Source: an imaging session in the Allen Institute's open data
# A motor cortex neuron that fired when it could earn nothing

For 21 minutes, a mouse's water depended on one neuron in its motor cortex. Whenever that cell fired during a trial, a water port slid towards the mouse's mouth. The cell looked like a good choice, because it had been active for about two thirds of the preceding rest. Yet during trials it was active only 3% of the time.

It had not lost the ability to fire. In about one pause in five, most often several seconds after a reward, it broke into bouts that made it about ten times as bright as its baseline. These earned nothing, and they held up the next trial for as long as 52 seconds. Most of its recorded neighbours kept the opposite schedule and came on when a trial began. The session suggests that a cell which fires readily at rest need not be available once the animal is working.

## The circuit and the task

The cells lay 125 micrometres deep in the primary motor cortex of a head-fixed adult male mouse, in the upper part of layer 2/3. Excitatory neurons in this layer are known to feed the output neurons of layer 5. Here they carried GCaMP6s, a protein that brightens when firing lets calcium into the cell. Twenty distinct, hand-picked cells were imaged about 19 times a second. Activity is given as a percentage of each cell's baseline brightness. "Active" means at least twice as bright as baseline, so isolated spikes may go uncounted.

One cell, the conditioned neuron, controlled the port. Each trial opened with the port withdrawing to its far position and a tone, together called the cue. The mouse then had 10 seconds in which brightness above a threshold stepped the port closer. If the port came within reach, a lick released water. The next trial could not begin until the neuron had fallen quiet. The mouse earned 29 rewards in 74 trials.

This session had an unusual addition. Every completed trial, rewarded or not, was followed by a pulse of blue light, typically 2.5 seconds long, during which imaging was blind. It is logged as photostimulation, and the mouse had earlier received two brain injections of unrecorded contents, so the light may have acted on neurons. The "wait" below is the time from the end of this pulse to the next cue, at least 2.25 seconds.

In other mice doing the standard task, the conditioned neuron's activity roughly doubles within 40 trials and success rises with it, while most neighbours change little (Daie and colleagues, 2026, preprint). All the measurements that follow come from one session in one mouse.

## The conditioned neuron fell quiet for most of the task

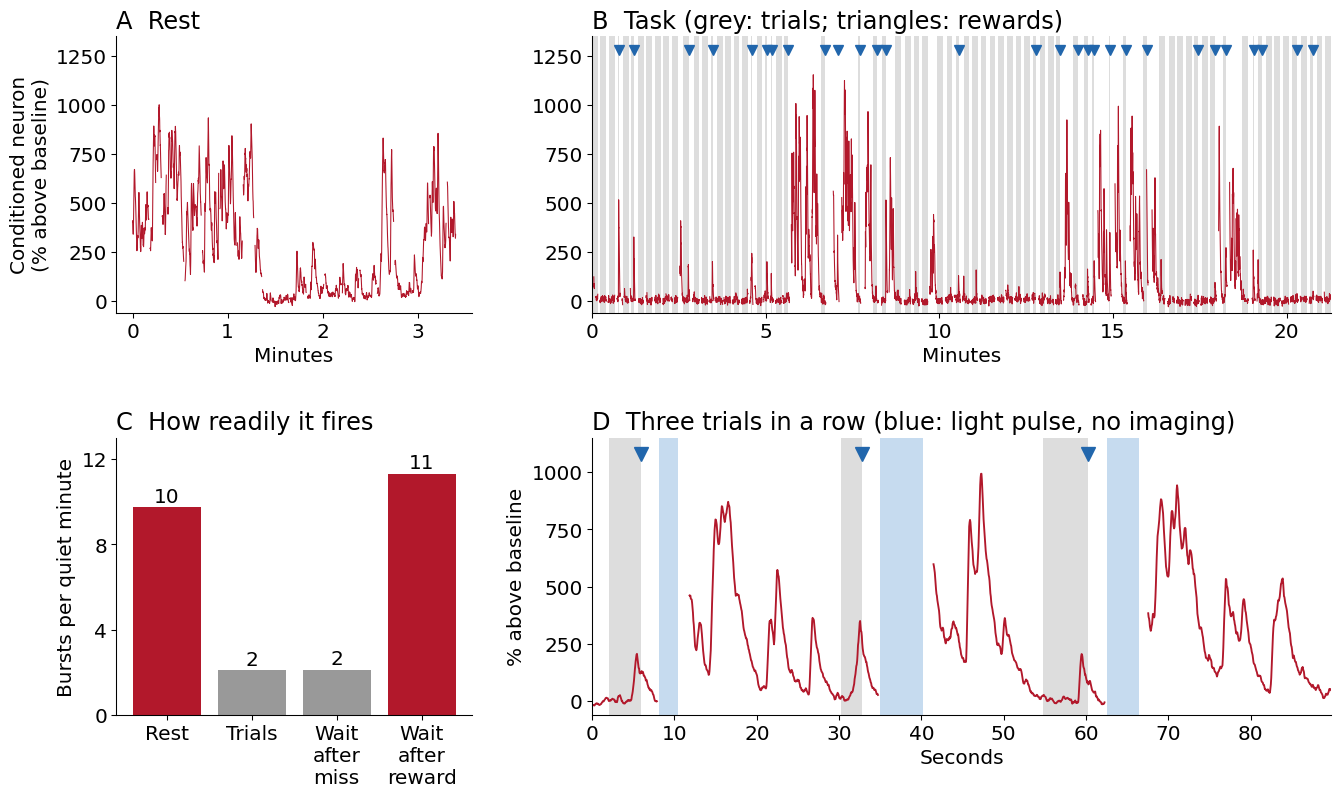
The conditioned neuron was active for 64% of a 3.4-minute rest recording and 66% of a shorter recording just before the task. It was active for 2.8% of trial time and 55% of waiting time. Of all its active time during the task, 87% fell in the waits, nearly all of it in just 14 of them, and only 7% in the trials.

The rules exaggerate this contrast. A trial starts only when the cell is quiet and tends to end when it fires, whereas a wait lasts as long as the firing does. A fairer measure is how readily the cell starts a burst when it is already quiet. It did so about 10 times per quiet minute at rest and 2.2 times in trials. These rates come from 9 and 19 bursts, so they are rough, but the drop stayed between threefold and sixfold under other definitions of quiet. Imposing the trial-start rule on the rest recording gave a similar answer. In the handful of mock trials that resulted, the cell was active about 21% of the time, against 4% for real trials with the drinking period included.

A pause alone did not release it. In the waits after misses it began only two bursts, about 2 per quiet minute, just as in trials. In the waits after rewards it began nine, about 11 per quiet minute, mostly flare-ups within a bout already under way.

Fading of the indicator cannot explain the silence, since large bouts returned as late as the nineteenth minute and the biggest task bouts matched those at rest. Movement of the brain is also a poor explanation. The microscope did report a depth shift of about 3 micrometres during bouts, but the baselines of 18 dimmer cells changed by a tenth or less while this one cell brightened many times over. The apparent shift may itself have been caused by the bright cell misleading the tracker.

The likeliest account is that the neuron's input depends on behavioural state. Being engaged in the task may remove its excitation or add inhibition, in a way that outlasts the brief pauses between trials.

## Its long bouts followed rewards, in clusters

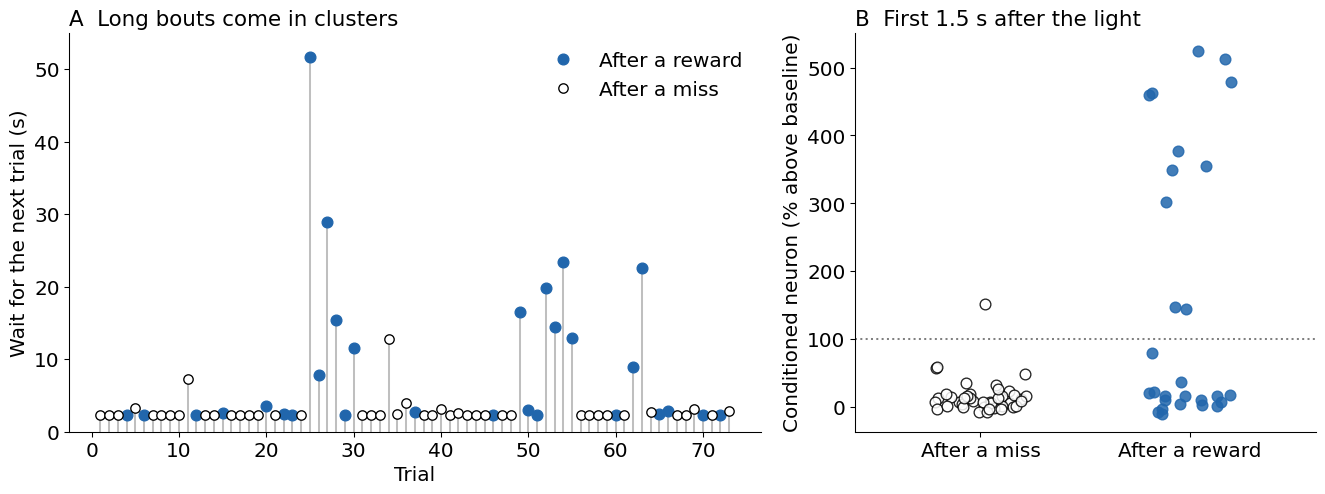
Fourteen waits contained a long bout, meaning more than 3 seconds of activity. These waits lasted from 7 to 52 seconds, with a median of 15, and together took up a fifth of the task. Their median peak was about 900% above baseline. The bursts that actually won water peaked at about 220%.

Long bouts followed 12 of the 29 rewards and only 2 of the 44 completed misses. The difference was already there in the first 1.5 seconds after the light, before the cell could have prolonged the wait. In that window it was active after 11 of 28 rewards and 1 of 42 misses with usable imaging.

A bout was not simply the tail of the winning burst. Before all 12 post-reward bouts, the cell had dropped below the active level by 2 seconds after the water. Three of them followed rewards that came with no visible burst at all. Nine began unseen and were already under way when imaging resumed after the light, 5 to 15 seconds after the reward. The bouts were not accompanied by drinking. Licking typically ended 2.7 seconds after the reward, and in 13 of the 14 long waits the tongue never touched the port.

Reward alone was not enough. None of the first seven rewards led to a bout, and the post-reward bouts came in three clusters, at roughly 6 to 9, 14 to 16, and 18 minutes. Rewards clustered at the same times, and 10 of the 14 trials after a bout succeeded, against 19 of the other 59. A slow state lasting minutes could therefore have favoured both. It is probably not the whole story, since the link between reward and bout usually survived shuffling outcomes within runs of six to eight trials (typically p = 0.01), and was borderline within runs of four.

The light is another candidate. Each pulse lasted about a fifth as long as the previous trial and its wait, so a bout lengthened the next pulse. Bouts followed 7 of the 10 rewards with pulses over 3 seconds, against 5 of the other 19, so the light may have helped sustain the clusters. But the cell fired just as strongly at rest without it, and bouts followed only 2 of 40 misses with short pulses and none of 4 with long ones. The recording just before the task contained eight similar blind periods, presumably light pulses, and the cell was brighter afterwards in only one.

My guess is that a drink sometimes let the mouse settle into a state like rest, releasing the cell. The port stayed near the mouth after a reward, and its presence could also have mattered.

## The cue switched on a different set of cells

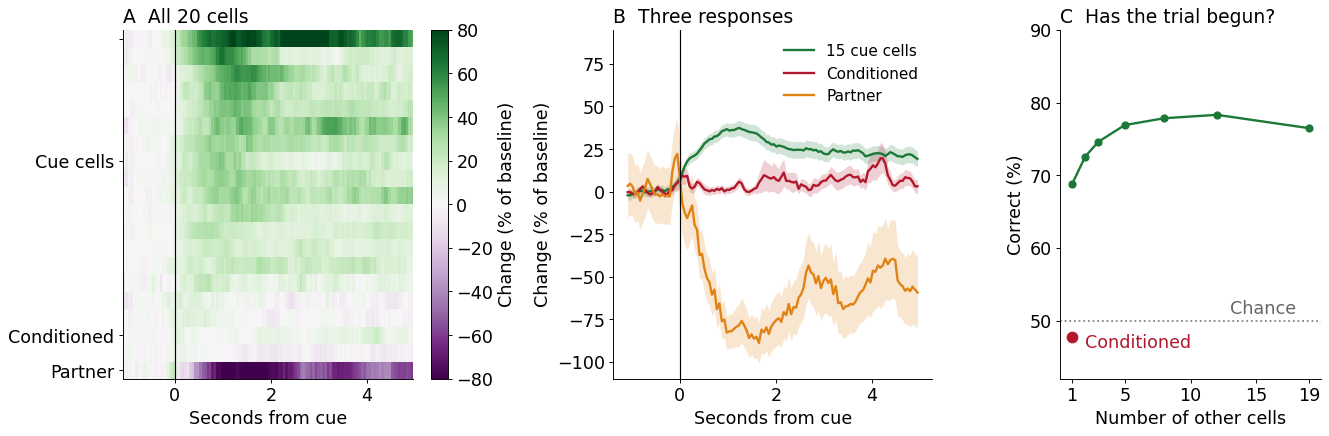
Fifteen of the 20 cells brightened when a trial began, by 15% to 78% of baseline. Together these cue cells rose by 34%, reaching half their peak about 0.2 seconds after the tone and peaking at 1.3 seconds. They stayed partly elevated for the rest of the trial. The conditioned neuron changed by 2%, no more than chance. That indifference may be by design, as experimenters in this task choose active cells with weak cue responses (Daie and colleagues).

The cue response was not a recovery from the light. It was larger after the long waits, when the light was well past, than after ordinary ones (51% against 30%). Nor was it a uniform glow from surrounding tissue, since three other neighbours changed by 6% or less, although the faintest responses could be background.

The division between cells extended beyond the cue. Twelve of the 15 cue cells were active more often in trials than at rest. The strongest went from never active at rest to active for a quarter of trial time. All five remaining cells, the conditioned neuron among them, were active more often at rest and in the waits than in trials.

A few cells were enough to signal that a trial had begun. On held-out trials, one neighbour distinguished the second before the cue from a second shortly after it with 69% accuracy on average. Three cells gave 75%, five gave 77%, and all 19 gave 76%, where chance is 50%. The conditioned neuron gave 48%. The early plateau suggests that the cells carry much the same message, perhaps partly through shared background light, and tend to fail on the same trials.

That message had no evident bearing on the outcome. The pattern of activity just after the cue predicted success no better than chance. The cue cells probably reflect a shared input tied to alerting, or to movements the mouse makes when the port withdraws and the tone sounds. Without measurements of body movement, these cannot be separated.

## A second resting cell was turned down by the cue

The conditioned neuron had to be quiet before every cue, so it could not reveal any suppression by the cue. Another cell could. This "partner", named only for its similar preference for rest, was active for 86% of rest, 61% of waiting time and 34% of trial time. It had no control over the port, which shows that a preference for rest can exist in a cell that is not being conditioned.

The partner dimmed after the cue on 57 of 68 trials, falling from about 160% above baseline to about 90%. It did so after 12 of 13 long waits as well. It shut down almost completely while the mouse drank, from an average of 109% shortly before a reward to 7% two seconds after.

It came back after a failed trial, whether because the trial ended or because of the light. From the last second of a miss to just after the light, the partner rose from about 100% to 190%, while the cue cells fell from 33% to 16%. The conditioned neuron hardly changed, going from 9% to 16%. The two resting cells were thus not interchangeable. An ordinary pause was enough for the partner, whereas the conditioned neuron seemed to need a rarer or deeper change of state. At rest the two rose and fell slowly together (correlation 0.5), but during the long waits their fluctuations were unrelated.

It is tempting to think that the cue cells silence the resting cells through local inhibitory neurons. Both resting cells did vary inversely with the cue cells, but weakly. The correlations were −0.27 for the partner and −0.21 for the conditioned neuron at rest, and −0.21 and −0.14 in long waits. The conditioned neuron's bouts also ended with at most a slight rise in the cue cells. A state signal pushing the two groups in opposite directions would explain this as well as direct competition would.

Opposite changes within motor cortex have a precedent. In layer 5, movement excites some neurons through an increase in drive that depends on noradrenaline, and quiets others by damping the voltage fluctuations that make them fire at rest (Schiemann and colleagues, 2015). A similar damping could be at work here. That is a guess, and the eight layer 2/3 cells in that study showed no average change in firing.

## Neighbours followed the winning burst

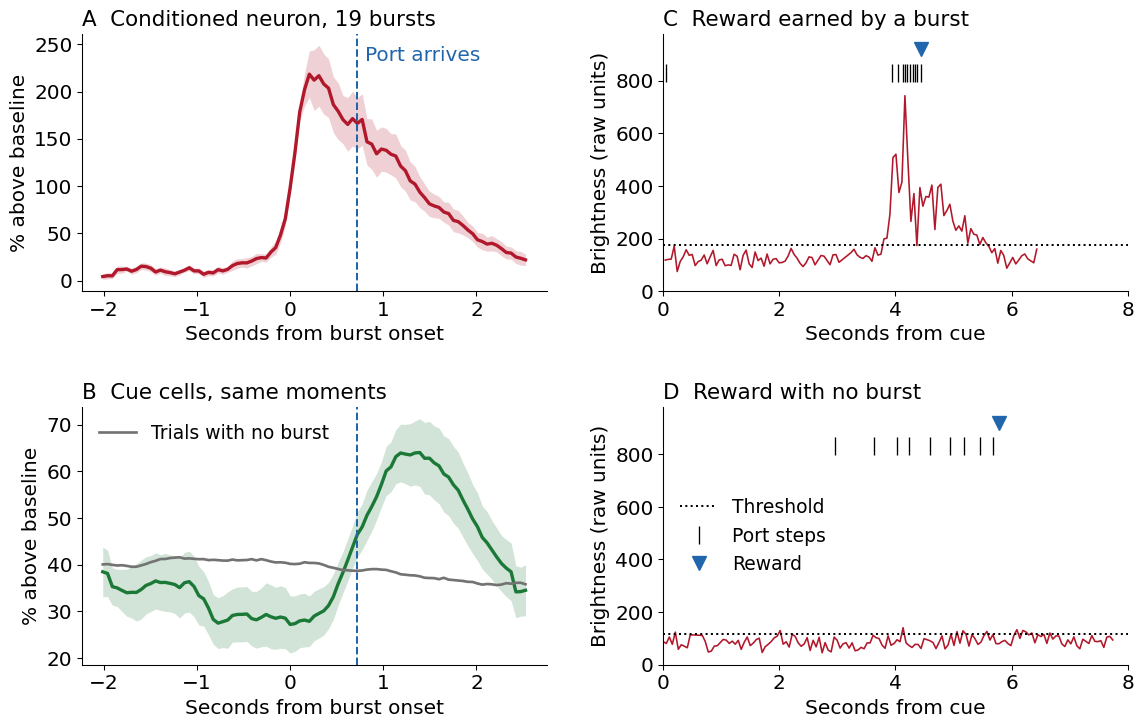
When the conditioned neuron did fire in a trial, it usually won. Of 19 bursts with a clearly recorded onset, 16 were in rewarded trials. They began anywhere from 0.7 to 8.3 seconds after the cue, with no fixed delay. The cell reached its peak about 0.3 seconds after onset, and the port arrived at a median of 0.7 seconds. The rewarded lick typically came about 0.1 seconds after the port.

None of the 19 neighbours showed a significant rise in the second before a burst. If anything the cue cells were quieter than at the same moments in trials without bursts, at 29% above baseline against 42%, although that difference was uncertain (p = 0.06). They rose only as the port came in, reaching 61% against 38% in the comparison trials (p = 0.008), and peaked about a second after the conditioned neuron did.

The cue cells therefore probably responded to the consequences of the burst: the approaching port, the licking or the water. The burst itself may have slipped out during a lapse in the task state, or it may have been driven by cells outside this small sample. Nothing recorded here shows the local population building up to it.

## Some rewards needed no burst

Eight of the 29 rewards arrived without the conditioned neuron being seen to double its brightness. In five of those trials the microscope's tracking briefly jumped about 300 micrometres off the cell. In four of the five it landed on brighter tissue, whose signal drove the port the rest of the way. In the other three trials the record was unbroken, and the cell's brightness, averaged over a third of a second, never rose even 50% above baseline. Across the session, 43% of the port's 483 steps came at least 1.5 seconds away from any clear burst.

Most of those stray steps came from a threshold close to the noise. In trials without bursts it typically sat only 1.6 standard deviations of frame-to-frame noise above the cell's usual brightness. Flickers over that line nudged the port, and about nine steps completed the journey. Some flickers may have been single spikes. Light from nearby tissue may also have contributed, since the otherwise quiet cell brightened slightly along with the cue cells (correlation 0.18).

For the circuit, this blurs the lesson. Learning from reward is thought to strengthen synapses whose activity helped to predict that reward. Here the port often moved while the cell did little, and stood still during the cell's largest bouts.

## The neuron showed no clear learning

Success rose from 2 of the first 10 trials to 9 of the 20 trials from 21 to 40, which looks like the usual learning curve. But eight of those nine came in trials 21 to 30, around when the threshold lay closest to the cell's baseline. The threshold was lowered five times and raised four times during the task, and ended about 30% below its starting value. The baseline meanwhile faded by about 20%. Changes in success therefore probably reflect changes in difficulty, at least in part.

Within trials, measured against its own baseline, the neuron stayed much the same. It began 2.1 bursts per quiet minute of trial time in the first half of the task and 2.3 in the second. The two halves yielded 14 and 15 rewards, of which 10 and 11 came with a burst. With so few bursts a modest gain could be missed, but there was no sign of the doubling seen in other mice. The cue cells' response showed no significant trend either.

Between trials the cell did change, with one long bout in the first 24 waits and 13 in the next 49. In other mice, learning also raises activity after reward and lengthens the pauses, though only by about a second (Daie and colleagues). The bouts could be a mistimed product of conditioning, but they never clearly exceeded what the cell already did at rest.

Several things could have held learning back: the cell's preference for rest, the noisy feedback, the shortness of the session, or an unrecorded action of the blue light. One session cannot choose among them. It does suggest a test. If behavioural state is the obstacle, cells that fire mainly at rest should be harder to condition than equally active cells that keep firing during trials. Tracking the mouse's limbs and pupil would show whether the long bouts mark the moments when it stops trying.

